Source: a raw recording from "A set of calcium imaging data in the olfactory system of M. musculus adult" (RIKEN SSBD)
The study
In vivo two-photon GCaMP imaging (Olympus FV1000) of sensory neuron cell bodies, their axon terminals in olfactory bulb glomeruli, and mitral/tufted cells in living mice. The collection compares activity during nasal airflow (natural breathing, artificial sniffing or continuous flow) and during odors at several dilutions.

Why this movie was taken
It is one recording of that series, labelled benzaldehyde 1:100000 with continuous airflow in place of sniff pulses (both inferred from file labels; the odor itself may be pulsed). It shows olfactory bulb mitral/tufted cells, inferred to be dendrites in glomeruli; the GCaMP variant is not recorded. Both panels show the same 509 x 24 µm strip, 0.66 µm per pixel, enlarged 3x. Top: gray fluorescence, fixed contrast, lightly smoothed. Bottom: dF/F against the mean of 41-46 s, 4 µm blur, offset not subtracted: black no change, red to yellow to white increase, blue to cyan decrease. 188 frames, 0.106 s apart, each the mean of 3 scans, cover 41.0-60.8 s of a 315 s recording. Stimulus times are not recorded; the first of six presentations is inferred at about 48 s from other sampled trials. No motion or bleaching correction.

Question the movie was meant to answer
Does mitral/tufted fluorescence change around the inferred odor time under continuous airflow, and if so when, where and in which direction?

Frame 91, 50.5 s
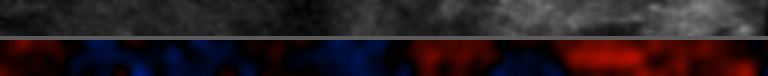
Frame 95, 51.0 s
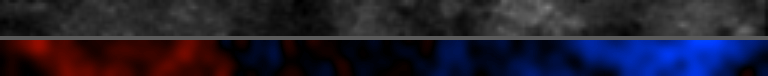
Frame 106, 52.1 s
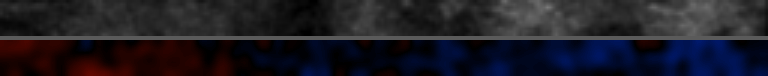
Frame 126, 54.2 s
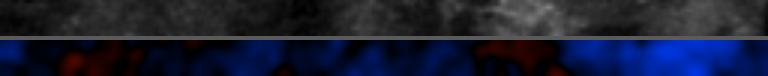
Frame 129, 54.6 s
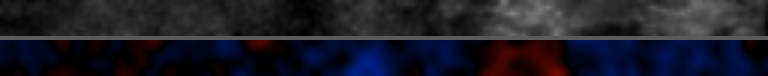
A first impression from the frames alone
After the response the outer glomerulus alternates between near-baseline and a deep low state. The notes record deep dips near 51.0, 54.2, 55.6, 57.3 and 59.8 s, with near recoveries at 53.9, 57.0 and 58.0 s. Pre-odor dips here stayed within 7%, so one large excitation is followed by about 10 s of repeated drops of roughly 12-18% with no new strong excitation. A single afterhyperpolarization or one fading pulse of inhibition should decay once. Repeated re-entry suggests switching of tonic sensory drive, recurring inhibitory bouts, or a rhythm unmasked by the response. Because the camera offset was not subtracted, true fractional dips may be larger. Tuft contrast falls with several dips, so intermittent depth movement is the main rival.

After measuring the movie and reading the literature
Old fluctuations ride on a lowered post-odor baseline
In this one recording, a spot in the mouse olfactory bulb stays dimmer for about ten seconds after a strong response at the presumed odor time, and its repeated plunges are mostly accounted for by the flicker it already showed before, seen from that lower level.

What cannot be tested comes first: this is one patch, in one movie, after one of six inferred presentations. No blank, breathing trace, calcium-independent channel or other presentation was available, and three measurements lean mildly against the reading below.

The outer patch responds strongly at about 49.2-50.4 s and then darkens. The first reader saw repeated entries into a deep low state and proposed switching drive or recurring inhibition. All five dips and three recoveries are there: -17.9% at 51.0 s, -16.6% at 54.2 s, about -14% at 55.5 s, -16.1% at 57.4 s and -14.4% at 59.8 s, against a pre-odor minimum of -6.8%. Both halves of the patch share them (r=0.94), the neighbouring patch hardly does (r=0.20).

But similar swings existed before. Dips of six points or more came at 1.26 per second before and 0.90 after, with the same width and nearly the same spatial profile (r=0.98). The clear change is in the mean: an undershoot recovering with a time constant near 0.7 s, then a level about 7% below baseline. Surrogates built from pre-odor fluctuations and placed on that level give 4.8-5.8 crossings below -12% (5 observed) in 12 of 12 model settings, and reach the observed depth without strain (p=0.16-0.33).

Against this: the fluctuations are somewhat larger (p=0.03-0.11) and slower (p=0.02-0.04); crossings below -14% number 4 against about 2 expected (p=0.09-0.20); and replaying the literal pre-odor trace stops at -15.9%, just short of -16.6%. Six-point bouts would be missed about half the time. So large switching is unlikely, weak bouts are open.

Movement does not explain the dips: displacement is essentially nil and fine contrast unchanged, and the patch dims while keeping its pattern, except possibly near 51 s. Scan averaging and display do not create the contrast. The short excerpt and early zero level do make a lowered mean look like repeated dips.

The cause of the lowered level is untested: adaptation of tonic input, inhibition, intrinsic after-suppression, or partly hemodynamics. Post-odor suppression of odor-excited mitral/tufted glomeruli lasting seconds is already reported (PMC13066794), and reduced glutamate drive accompanies mitral/tufted suppression (PMC8059884). The source paper was not found. This is best read as ordinary post-odor suppression seen through ongoing fluctuations.

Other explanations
1. Weak recurring inhibitory bouts, or fluctuations made modestly larger and slower: ~14%. For: the SD, centroid and below -14% results above. Against: dip rate and width not raised, same spatial profile, neuropil SD unchanged (p=0.33-0.41). Large two-level switching is less likely still (~3%): 8-point bouts would have been caught 94% of the time.

2. Depth or lateral movement producing the dips: ~4%. For: structural correlation falls with dips (r=0.68 after, 0.54 before) and to ~0.6 near 51 s, where a few bright elements stay while the rest dims. Against: whole-strip shifts essentially zero, high-pass contrast 0.121 vs 0.123; pattern kept while dimming (low vs high r=0.97, slope 0.76; pre-odor r=0.97, slope 0.80); P520 does not follow (r=0.20). Dimming alone lowers pattern correlation. A small depth change near 51 s only is not excluded.

3. Bleaching or laser drift: cannot give the local 7.5-point shift or its partial return (-4.8% at 58-60.8 s), but may give the 0.7-3.4 points elsewhere, so part of the level shift may be shared.

4. Blood-volume dimming of the plateau (a cause of the shift, not of the dips): ~10%. Against: dark gap keeps its relative darkness (0.33-0.35). No calcium-independent channel exists.

5. Breathing rhythm: ~1.4 Hz before the odor (AR(1) p=0.07 outer, 0.01 neuropil, six areas) not detected after. No breathing trace.

6. Display or averaging: each frame averages 3 scans; coarser averaging keeps the pre/post contrast (SD 3.20 vs 3.82). The gray panel correlates with the colour panel at r=1.0, and gives detrended SD 6.6 vs 7.2. The missing offset and black level change the percentage, not timing. The EXCERPT matters most: 8 s before and one odor, with the zero set to 41-46 s, is what makes a lowered mean look like repeated dips.

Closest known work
Nearest opened: PMC13066794 (passages read): mitral/tufted glomerular dendrites in Thy1-GCaMP6f mice; glomeruli excited by odor are suppressed after offset and patterns persist for seconds or longer. Same: post-odor suppression of a responding glomerulus for seconds. Differs: 5-s odor, 10 repeats, hundreds of glomeruli; no analysis of dip bouts or fluctuation size found in the passages read. Left as new here: only that one patch's fluctuations continue on the lowered level, perhaps slightly larger and slower, from one trial.

PMC8059884 (passages read): suppressive MT calcium responses nearly always accompanied by reduced glutamate signal; input adaptation is one suggested cause. Differs: suppression analysed mainly during odor.

PMC13116878 (passages read): ongoing calcium fluctuations and airflow-supported basal activity in glomeruli. Differs: ratiometric sensor, awake, not post-odor dynamics.

PMC6597857 (passages read): suppression visible only when ongoing activity is high.
PMC3610170 (passages read): fluorescence fluctuations follow sniffing.
PMC3027679 (opened, no match for the post-odor terms): artificial nasal flow, rat mitral/tufted units.

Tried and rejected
Gray-panel dF/F: same trace (r=1.0) but about 1.7-1.9 times larger, to -31%, because of display black level; colour panel used. A script error in a check was rerun as a check. Gaussian-mixture state test: weak by injection, not relied on. Loss of the ~1.4 Hz rhythm: marginal, dropped. Motion, contrast and dark-gap checks did not account for the dips. Undershoot vs response/baseline gave only r=-0.56 and dips vs response/baseline r=-0.49, partly because the gray panel saturates; so a match to the response map is only rough. My first surrogate used one AR order and one trend; a check varied both and weakened the fit below -14%.

